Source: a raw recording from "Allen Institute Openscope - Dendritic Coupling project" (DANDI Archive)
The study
A dual-beam two-photon mesoscope records two depths of a visual cortical area at once in awake, head-fixed mice free to run on a wheel. Mice were habituated to Gabor-patch sequences and natural movies, whose patterns were violated in later sessions.

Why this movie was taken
It is one of many recordings, not chosen for what it shows; here the movies play in their habitual forward direction. Male mouse 661749 (Cux2-CreERT2;Camk2a-tTA;Ai93, 93 days old), anteromedial visual area. Layer 2/3 pyramidal neurons express GCaMP6f (brighter when calcium rises with activity). Left: nominal depth 60 µm, aimed at apical dendrites (may include upper somata). Right: 165 µm, aimed at cell bodies. Bright cells can ghost at the same spot in the other panel. The clip lasts 50.12 s (160 frames, each averaging 3 raw frames taken at 9.5 Hz). Motion-corrected and denoised by the authors; contrast fixed, separate per panel; scale not recorded. Movies: 'flower' 0.7-9.7 s, 'Touch of Evil' 10.7-19.7 and 20.7-29.7 s, 'flower' 30.7-39.7 s, 'worms' 40.7-49.7 s, with 1 s blanks between. Mean running speed is 0 until 40 s, then 24, 27, 22 and 11 cm/s per 2.5 s.

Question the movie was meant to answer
Does coupling between apical dendrites and cell bodies depend on how well visual input matches predictions?

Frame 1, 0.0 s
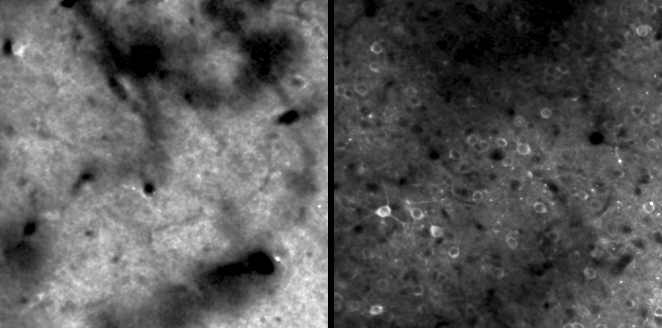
Layer 2/3 pyramidal neurons of the anteromedial visual area are sampled here at two points along their input path. Their cell bodies lie in the deeper plane, and their apical dendrites climb toward the pia and branch in the shallow one. In cortex generally, basal dendrites receive much of the feedforward and local drive, while apical tufts receive more long-range feedback, which may carry predictions. Spikes can also travel back into the tuft, and strong dendritic events can promote firing. The experiment asks whether this coupling depends on how well visual input matches expectation; here familiar movies play in their usual order, a baseline.

The mouse is standing still and the first movie has not begun. Most deep somata appear as thin rings, because GCaMP6f fills the cytoplasm and is largely excluded from the nucleus. One cell stands out with its proximal dendrites, and a few neighbours are also bright; they may be active or simply express more indicator, which one frame cannot separate. The shallow plane is a dense felt of unresolved processes with a few bright puncta, probably dendritic or axonal segments. Blood vessels, which lack indicator, leave dark gaps, and the larger superficial ones probably shade the tissue beneath.

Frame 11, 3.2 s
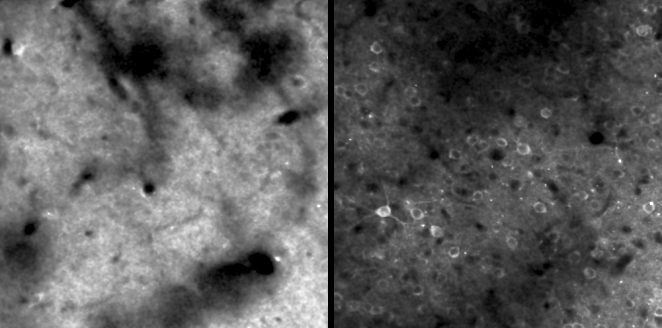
Layer 2/3 stays sparse, but the few neurons that fire are partly grouped in time. The bright soma near the lower edge of the deep plane has dropped to background by 0.6 s, before the flower movie starts, so its starting brightness was a calcium transient that was already ending. About 1.2 s into the movie, a different soma, below the cell with visible dendrites, rises with a short process, peaks at 1.9-2.2 s and has lost most of its signal by 3.2 s. A mid-plane ring-shaped neuron brightens over the same two frames, and two other cells rise weakly with it. Each probably fired a short burst or a few spikes, after which calcium was pumped out and GCaMP6f released its calcium. Their shared timing would fit a common visual drive, but one presentation cannot show that the image caused it.

The cell with visible dendrites and its bright neighbours barely change, which favours high indicator expression or steadily raised calcium over discrete bursts. The shallow plane shows no clear matching event, but the parent cells' tufts cannot be identified there, so this says nothing yet about coupling.

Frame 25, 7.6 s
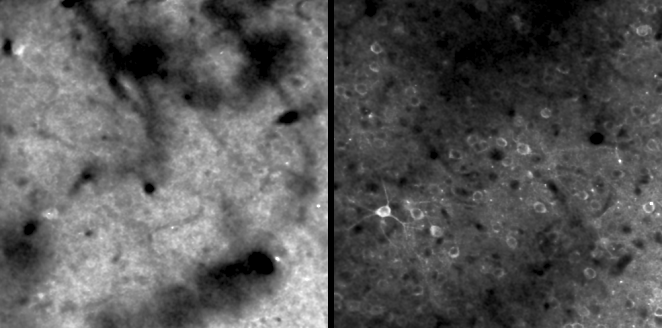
A few layer 2/3 neurons fire together and others follow singly, so the population stays sparse while the mouse stands still and the flower movie runs. At 3.8 s a compact source below the cell with visible dendrites, just beside the soma active at 1.9 s, brightens along with at least three scattered cells. Two of those three are back near background by 4.1 s, whereas the compact source is still bright at 4.7 s and fades by 5.4 s. One vessel-shaded soma flares at 4.4 s, and by 5.4 s another, deeper in the shadow, has lit up and nearly faded by 6.0 s. Such rises and decays within a second or two fit short spike bursts read out by GCaMP6f; without repeats, visual drive remains only a possibility.

A punctum appears in the shallow plane at 3.8 s, but it sits over the compact deep source and is probably its optical ghost, not a tuft event. By 7.6 s the dendrites of the steadily bright cell stand out more. A small depth shift may explain this as well as a modest calcium rise.

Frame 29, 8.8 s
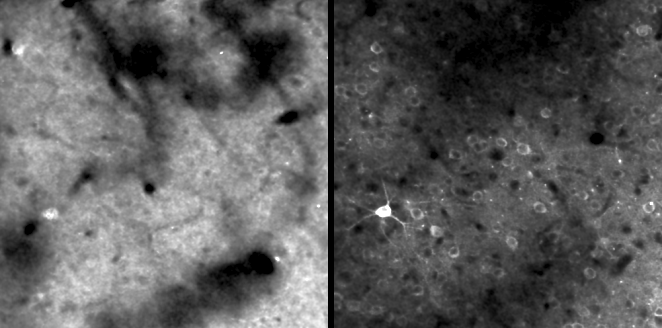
The brightest layer 2/3 neuron, the one with visible dendrites, now fires what is probably a burst. Its calcium climbs from 7.9 s, peaks near 8.5 s and is already falling at 8.8 s. Soma and proximal dendrites brighten together while adjacent neurons hold steady, so this is a calcium rise, not a depth shift, and the brightening noted at 7.6 s was probably its start. This cell therefore adds discrete transients to its high baseline, which the 3.2 s note had thought less likely.

Back-propagating spikes opening dendritic calcium channels would explain the shared rise, but the sampling is too slow to show where it began. The dendrites dim sooner than the soma, as expected if thin branches clear calcium faster, although the soma may be clipped at the display limit.

The brightening shallow spot lies exactly over this soma, so it is probably a ghost. A small shallow punctum elsewhere also brightens without a matching soma, perhaps a dendritic or axonal event of unknown parentage.

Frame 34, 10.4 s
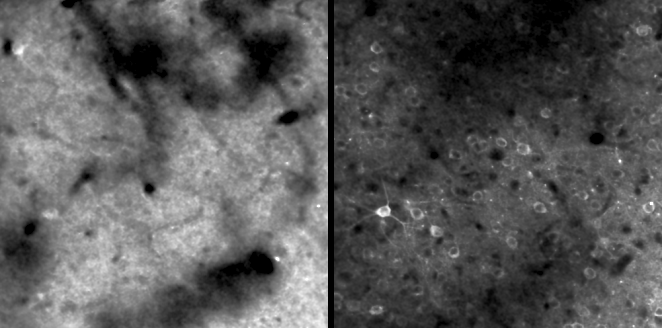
The brightest layer 2/3 neuron has ended its burst and is clearing calcium back to its high resting level. By 9.5–10.4 s the nucleus shows as a dark centre again and the proximal dendrites have thinned. The shallow spot above this soma fades alongside it, supporting a ghost rather than tuft activity. Because that spot is not clipped, its steep drop between 8.8 and 9.1 s suggests somatic calcium also fell quickly, which weakens the earlier hint that dendrites cleared faster.

The shallow punctum without a matching soma is gone by about 9.5 s, so it was a brief local event, in a dendrite or axon of unknown parentage.

Activity passes to a neuron near the lower edge of the deep plane, the same cell whose transient was ending at 0.0 s. It rises only slightly by 9.1–9.5 s, jumps in the first frame after the flower movie ends at 9.7 s, peaks at 10.1 s and is dimming at 10.4 s. That timing suggests a response to the image going off, although the small earlier rise and a single trial leave chance open. The rest of the population stays quiet into the blank.

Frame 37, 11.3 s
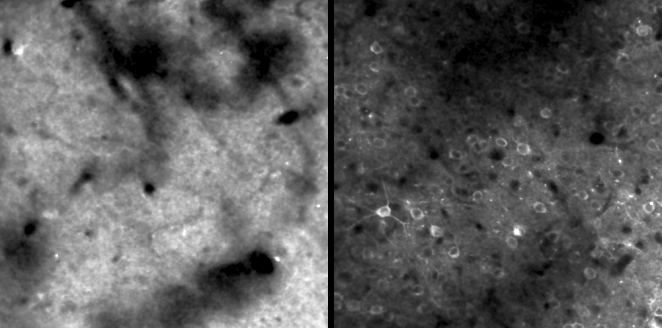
Many layer 2/3 elements now become active almost together, within about 0.3–0.6 s of 'Touch of Evil' starting. The deep plane is quiet at 10.7 s. By 11.0 s a source beside a dim, ring-shaped neighbour has brightened sharply, and it is brighter still at 11.3 s, as expected for strong, probably burst firing. Branching fine processes and puncta all along the right side of the deep plane light up over the same frames, and a few other somata brighten weakly. The neuron near the lower edge fades as its calcium clears.

This clustering fits a response to movie onset, though one trial cannot prove it; the same clip restarting at 20.7 s offers a test. The active processes may be dendrites or axons, including axons from labelled cells in other visual areas.

In the shallow plane two spots brighten. One lies over the strong deep source and is probably its ghost. The other, a small punctum, has no active source beneath it, so it is probably local dendritic or axonal activity at movie onset; its parent cell is unknown.

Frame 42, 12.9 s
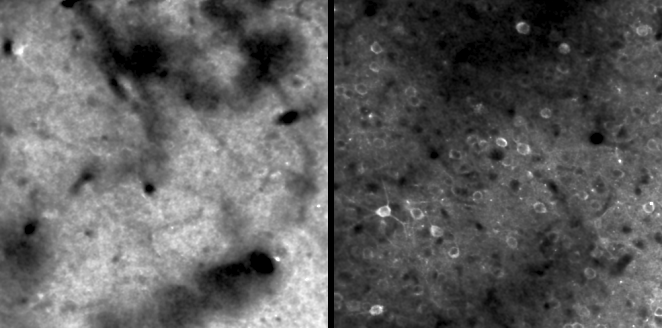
The activity clustered around the start of 'Touch of Evil' ends within about a second, and firing passes to other layer 2/3 neurons while the movie continues. The fine processes have mostly dimmed by 11.7 s. The source called a strongly firing soma at 11.3 s shrinks to a punctum and is nearly gone by 12.0 s without ever showing a ring, so it could instead be a dendrite cut in cross-section or the edge of a cell body.

A ring-shaped neuron in the middle of the deep plane starts rising by 11.7 s, stays bright from 12.0 to 12.6 s and is falling at 12.9 s. That plateau suggests spiking continued for several hundred milliseconds.

At 12.9 s three widely separated somata brighten within one frame, two beneath the vessel-shaded tissue and one near the lower edge. A shared movie feature or common network input could align them, but so could chance. The shallow plane shows no clear matching event, and its onset punctum has faded.

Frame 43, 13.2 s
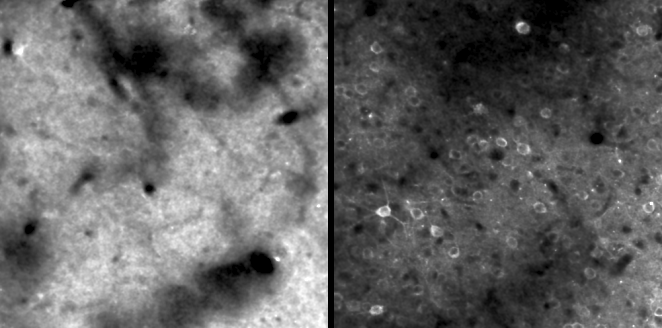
The three layer 2/3 neurons that lit up together now part ways, so a near-simultaneous start did not bring a shared response. Of the two beneath the vessel-shaded tissue, the one nearer the edge of the field brightens further and its ring fills in, which suggests it kept spiking, while its neighbour falls to about half its peak within one 0.3 s frame. The neuron near the lower edge dims only slightly. The neighbour probably fired only a spike or two, since a longer burst would leave calcium that GCaMP6f reports for longer. Common input could still have started all three, but chance remains as plausible.

The mid-plane ring-shaped neuron keeps dimming, as its calcium clears, and a small cluster of puncta above it brightens slightly, perhaps a dendrite or the edge of a soma.

In the shallow plane, a faint spot appears over the strengthening soma and is probably its ghost. The surrounding felt also brightens across the whole tissue, by about 4%, and the deep neuropil rises more weakly with it. Many fine dendrites and axons probably became active together, as in a brief change of brain state; a brightness artefact shared by both planes is not excluded. No tuft event can be matched to the three cells.

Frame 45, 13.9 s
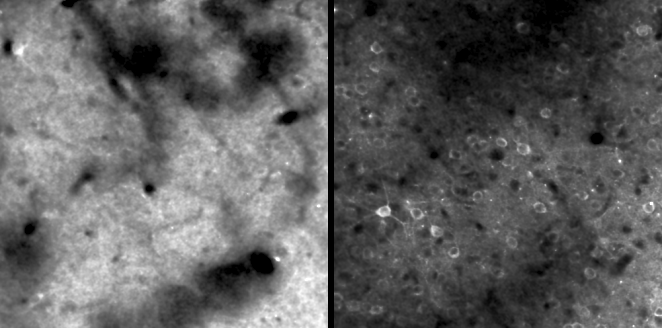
Two layer 2/3 neurons that stayed active after the near-simultaneous start now fall silent while 'Touch of Evil' continues, and another takes over. The neuron near the lower edge is much dimmer by 13.6 s. The stronger one beneath the vessel-shaded tissue is only partly dimmed then and is a faint ring by 13.9 s. Its larger calcium load, or slightly later spiking, probably explains the lag as calcium is cleared and GCaMP6f releases it. The small cluster of puncta above the mid-plane neuron is gone by 13.6 s, so that was a brief event, while the brightest neuron keeps its high baseline. Meanwhile a soma cut by the upper left edge of the deep plane climbs to its peak at 13.9 s, about 3.2 s into the movie.

The faint shallow spot over the stronger soma fades by 13.6 s, supporting a ghost, and one brightening over the edge soma is probably its ghost as well. The tissue-wide brightening of the shallow felt lasts through 13.6 s and is largely over by 13.9 s, so the processes behind it were active together for only about half a second.

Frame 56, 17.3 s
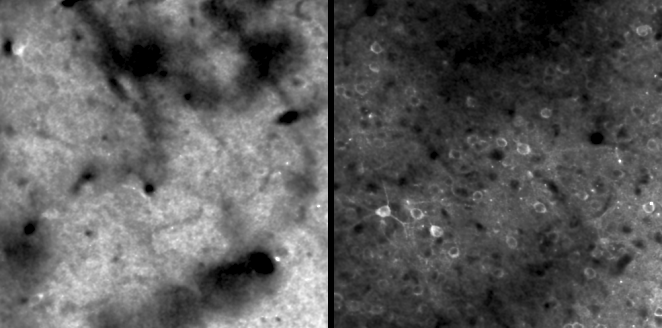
Layer 2/3 has few strong transients for about three seconds of 'Touch of Evil' while the mouse stands still. The stronger neuron beneath the vessel-shaded tissue and the soma at the upper left edge finish clearing their calcium and fade. The quiet is not complete: at 15.8–16.4 s a few weaker somata and some of the fine processes toward the right of the deep plane brighten briefly, and the shallow felt rises slightly with them. So the burst of activity after movie onset was not sustained by continuing visual input, though only a small patch of cells is sampled.

At 17.3 s a bright neighbour of the neuron with visible dendrites, steady until now, brightens and its ring fills in. It probably has begun a short burst on top of high indicator expression or raised resting calcium. The brightest cell does not rise with it, so the two are not simply firing together. The shallow felt shows no clear tuft event.

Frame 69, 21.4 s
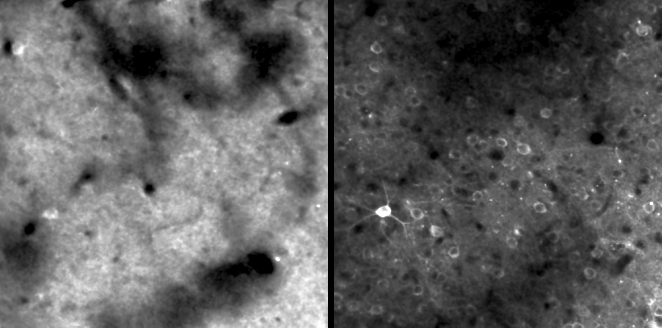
Layer 2/3 repeats its response to the start of 'Touch of Evil'. By 21.1–21.4 s, within 0.7 s of the restart, the same fine processes toward the right of the deep plane brighten again, most about as strongly as the first time, together with the same small source beside a dim ring-shaped cell, which is weaker. So many elements repeating at the same delay makes a visual onset response likely.

The neuron near the lower edge fires at 19.9–20.2 s, starting in the first frame after the movie ends at 19.7 s. It also rose at the previous offset, so it probably responds to the image going off.

The brightest neuron meanwhile enters its second and longer active phase, probably spiking repeatedly. Its soma brightens from about 19 s, its dendrites and shallow ghost peak near 20.8 s, and it dims by 21.4 s. The climb starts before the movie ends, so neither offset nor restart triggered it.

At 20.2–20.5 s, in the blank, a soma at the lower left edge of the deep plane lights up with an oblique dendrite, and a shallow spot several soma widths away rises with it. No deep source lies beneath that spot, so it is not a ghost. It may be the slanting apical dendrite of this or another active cell.

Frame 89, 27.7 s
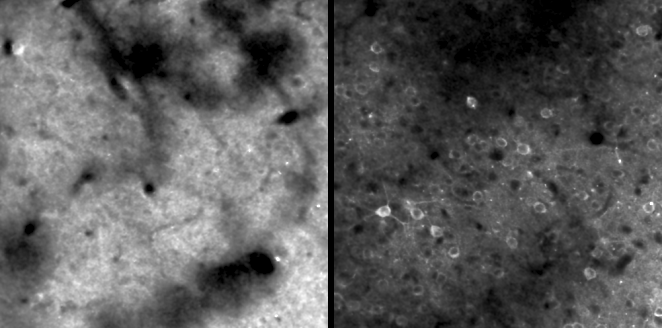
Layer 2/3 follows the scenes of 'Touch of Evil' beyond its onset: several neurons fire at nearly the same moment as in the first run. The fine processes and the small source have faded by 22.4 s, as before. The stronger vessel-shaded soma then peaks at 22.7 s, 2.0 s into the clip against 2.5 s before; a soma at the right edge peaks at 23.3 s, 2.6 s in as before, and the one at the upper left edge at 24.3 s, 3.6 s in against 3.2 s. Shared timing in a repeated movie points to visual drive. The brightest neuron returns to its high baseline by 23.6 s.

Other firing is not tied to the scene. A bright neighbour of the dendrite-bearing cell bursts at 25.2–25.5 s, 4.8 s in, whereas it fired 6.6 s into the first run. At 26.2–26.8 s at least five neurons become active together, with no such cluster at the matching point before. One, touching the dendrite-bearing cell's neighbour, fills in strongly with two dendrites; a vessel-shaded soma stays raised past 27.7 s, probably from a longer burst.

The soma at the lower left edge is in this cluster, and the displaced shallow spot seen with it at 20.5 s brightens again. This repeats the pairing, but the other active cells could equally own that spot. Spots over the strong somata are probably ghosts, and a short shallow streak at 26.2–27.1 s has no soma beneath.

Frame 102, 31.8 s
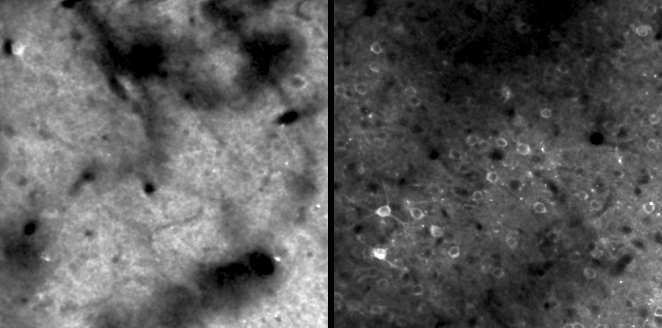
Layer 2/3 responds to the end of 'Touch of Evil' in one cell, then to the restart of 'flower' in several. The vessel-shaded soma fades by 29.0 s, and the closest neighbour of the dendrite-bearing cell fires briefly at 28.4 s. At 29.9 s, just after the movie ends, the neuron near the lower edge fires again, more weakly. It has now done so at three offsets in a row, which makes an off response likely.

At 31.2 s, 0.5 s into 'flower', a soma near the edge of the field lights up; it did not do so in the first run. By 31.8 s the neuron below the dendrite-bearing cell has risen strongly, with a proximal dendrite, probably in a burst, and a mid-plane ring and a vessel-shaded cell brighten too. These cells occupy the same positions as those that rose together at 1.9 s, so the group fires about 1.1–1.2 s into both presentations. That favours visual drive, left open earlier.

The faint shallow spot over the strong cell is probably a ghost. A beaded shallow process brightens from 29.9 s, peaks at 30.3 s and is fading at 30.6 s, without an active soma beneath. It could be dendritic or axonal activity evoked by the movie's end, though it showed no such rise at the two earlier offsets.

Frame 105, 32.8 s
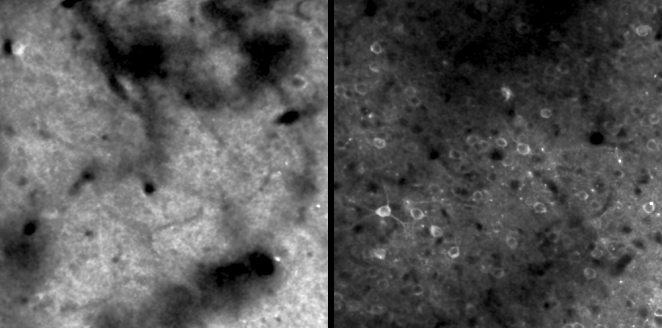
The layer 2/3 response soon after "flower" restarts breaks up into separate, brief firing episodes, so these neurons do not share one time course. The strong neuron below the dendrite-bearing cell declines steadily from 31.8 s and is down to less than half its peak by 32.8 s, as calcium is cleared and GCaMP6f releases it. Its rise and fall closely match those in the first "flower" run, to within about one 0.3 s frame, which strengthens the case for visual drive.

The mid-plane ring loses about half its signal within one frame, probably after only a few spikes. The vessel-shaded cell dips slightly at 32.2 s, then flares at 32.5 s, suggesting a second round of spiking; another mid-plane ring dips and rises again in the same frames. In the first run the vessel-shaded cell rose only weakly, so the response varies between trials. A ring-shaped soma to the right of the strong cell peaks at 32.5 s, 1.8 s into the clip against 3.1 s before, and another, above the dendrite-bearing cell, peaks at 32.8 s.

The shallow spot over the strong soma disappears as that soma dims, supporting a ghost. A short shallow streak at 32.8 s may be local dendritic or axonal calcium.

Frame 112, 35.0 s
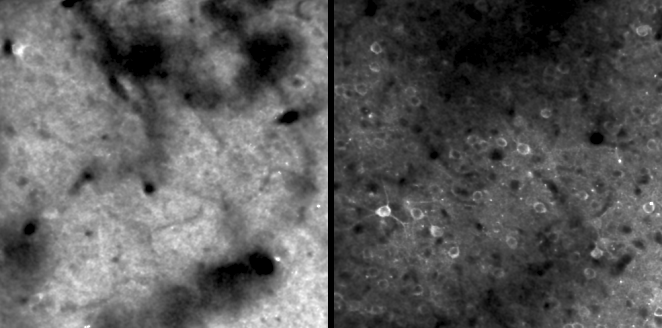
Layer 2/3 first completes its response to the "flower" restart, then one neuron fires alone while the mouse still stands. The vessel-shaded cell fades by 33.4 s, and the strong neuron below the dendrite-bearing cell is no longer distinct by about then, as residual calcium is cleared. The patch stays quiet until a soma near a vessel, toward the lower right of the deep plane, brightens by 34.4 s. It fills in further at 34.7 s with a short proximal process above it, then is much dimmer at 35.0 s. Bright for only about 0.6 s, it probably fired a short burst, with calcium entering soma and dendrite together. No such burst was noted at the matching point of the first "flower" run, so the image probably does not time it reliably.

The dendrite-bearing cell brightens modestly at 35.0 s, perhaps starting another active phase. A shallow spot appears at the bottom edge without an active soma beneath, possibly local dendritic or axonal calcium.

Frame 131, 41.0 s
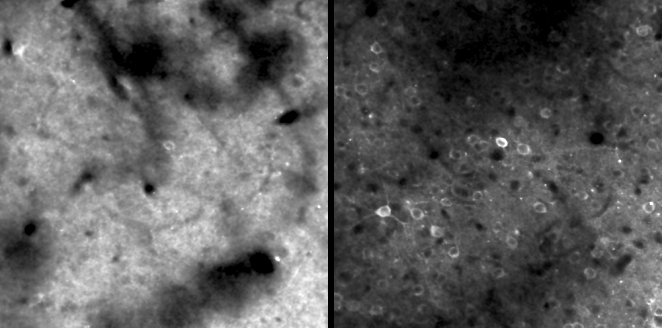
Layer 2/3 processes in the shallow plane become active together, while the deep somata stay mostly quiet. At 37.8 s, late in "flower", several scattered puncta brighten together between and beside the shallow vessels, and nearly all have faded by 39.1 s. Such shared timing suggests one neuron's tuft branches, or the boutons of one branching axon. No deep source is active with them, so they are not ghosts, but the parent cell may lie elsewhere and coupling remains untested.

The end of "flower" at 39.7 s again brings the neuron near the lower edge to fire, at 40.0 s. It has now responded at all four movie ends. The beaded shallow process last seen after the previous offset also brightens again, at 40.3 s in the blank, so it may be an off-responsive dendrite or axon too.

At 41.0 s, 0.3 s into "worms", the small source and some of the fine deep processes that answered both "Touch of Evil" starts brighten again, more weakly. They did not answer either "flower" start, so they seem selective for what appears. A mid-plane ring-shaped neuron also brightens strongly; the matching shallow ring is probably its ghost. Running starts around now as well, so vision and locomotion cannot be fully separated.

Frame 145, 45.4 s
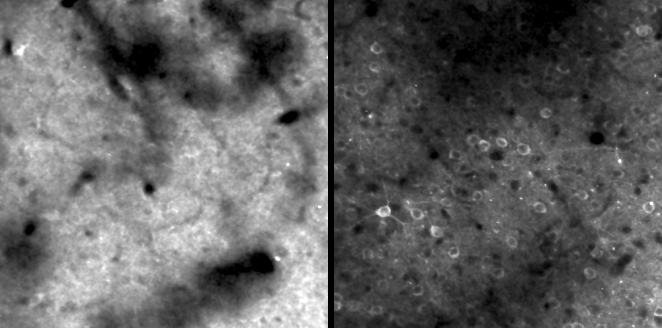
Layer 2/3 shows no abrupt patch-wide rise when the mouse begins to run at over 20 cm/s; a few neurons instead fire strongly and repeatedly. The mid-plane neuron fills in by 41.3 s, and a soma beside the dendrite-bearing cell flares by 41.6 s, probably both in bursts. Both are dimmer by 42.6 s and brighten again together at 43.2 s, along with a soma at the lower left edge, suggesting renewed spiking from a shared drive or by chance; the first two are low by 43.8 s. Movie content and running remain confounded. The shallow ring fades with the mid-plane soma, as a ghost would. By 45.1–45.4 s the diffuse signal of the shallow felt and, more weakly, of the deep neuropil begins to climb, several seconds after running started.

At 43.8 s a long, thin process in the deep plane lights up along its length, together with a bright spot at its bend, and has mostly faded by 44.8 s. Its extent suggests calcium entry driven by propagating spikes, in a dendrite or axon, rather than one local synaptic input. No soma is clearly active with it. The matching shallow spot copies the deep one at the same small offset as other ghosts, so a ghost is most likely and coupling stays unresolved.

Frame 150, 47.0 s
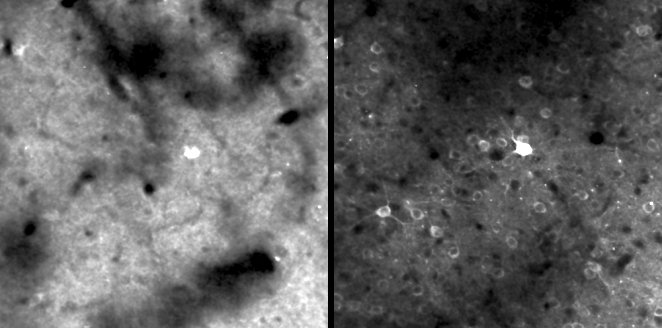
Two close neighbours in the mid-plane cluster of layer 2/3 neurons now burst strongly in succession, while the ring-shaped cell between them stays unchanged. The first fills in by 45.7 s, stays at full brightness until 46.3 s, and is nearly a ring again by 47.0 s. The second starts rising by 46.0–46.3 s, before the first has faded, and fills in completely by 47.0 s with a proximal dendrite, as expected if spikes carry calcium entry into it. One might have helped drive the other, but separate inputs are just as plausible, and "worms" and running are both still under way.

By 47.0 s a soma touching the second cell, another beneath the vessel-shaded tissue, and one at lower right with a process also brighten, as do two at the left edge, so activity is less sparse. The diffuse signal in both planes peaks around 45.7–46.6 s, about 5% above its earlier level. Many unresolved dendrites and axons are probably more active, which fits a raised brain state during running; it comes some five seconds after running began, and the movie could also contribute.

The shallow spots switch on and off over these two somata in turn, as ghosts would, so they show no tuft coupling. The long process active at 43.8 s, which runs toward the second cell, does not brighten with it, making that soma an unlikely parent.

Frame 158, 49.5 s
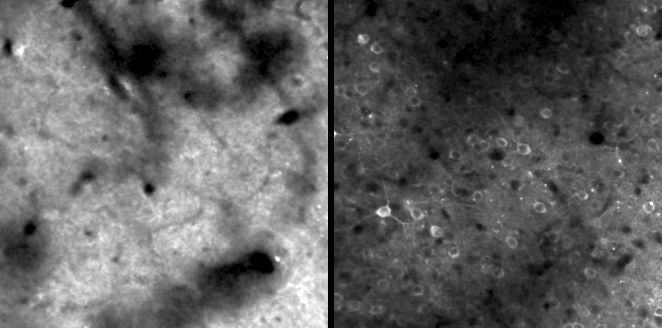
The brief cluster of layer 2/3 activity breaks up within about a second, and the patch returns to sparse somatic firing before "worms" ends. At 47.3 s the second mid-plane neuron is still at full brightness, the vessel-shaded and lower-right cells are brighter, and one more soma flares. By 47.9 s these others have faded, while the second neuron is only partly dimmed. It becomes a ring again by about 48.5 s, so its larger calcium load, probably from a longer burst, took longer to clear. The mouse slows over this period, so less locomotor drive is possible, but brief clusters also ended while it stood still. The diffuse signal in both planes stays somewhat raised, so the unresolved processes have not quietened with the somata.

At 49.2 s a lone soma near the upper left edge of the deep plane brightens, and it is already dimmer at 49.5 s.

The shallow spot over the second neuron nearly vanishes by 47.9 s, as a faint ghost would. No tuft response can be tied to these bursts, so coupling remains unresolved.

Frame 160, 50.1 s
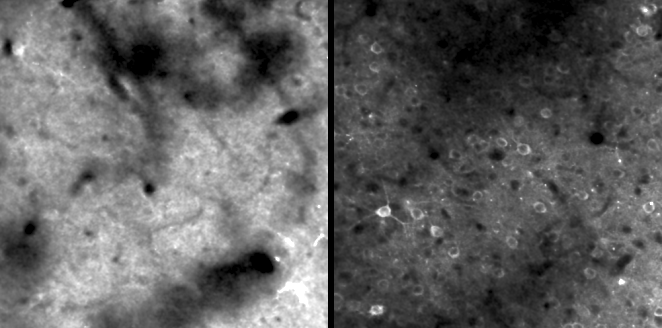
The end of "worms" at 49.7 s is followed at once by activity in both planes of layer 2/3. The neuron near the lower edge of the deep plane fires from 49.8 s, so it has now responded after all five movie ends; it is probably driven by the image going off. The beaded shallow process also brightens faintly, as after the two previous offsets.

A branching process in the shallow plane becomes strongly active, the clearest candidate yet for an apical tuft event. Beside the large vessel near the lower right edge, several branches and a broad junction hardly change at 49.5 s, rise at 49.8 s and brighten together at 50.1 s, probably as one neuron's dendrites fill with calcium. The rise therefore follows the offset, but one occurrence cannot show that the offset caused it.

A compact spot almost directly beneath, in the deep plane, brightens in step. It is far brighter than the shallow branches and does not share their shape, so it is unlikely to be their ghost. It could be the same cell's apical trunk in cross-section, with its soma deeper. No ring-shaped soma lights up there, so neither back-propagating spikes nor a dendritically generated event can be singled out.

The lone upper-left soma is clearing its calcium, and one at upper right brightens by 50.1 s. The recording ends with the shallow event still rising, so its link to somatic firing stays open.

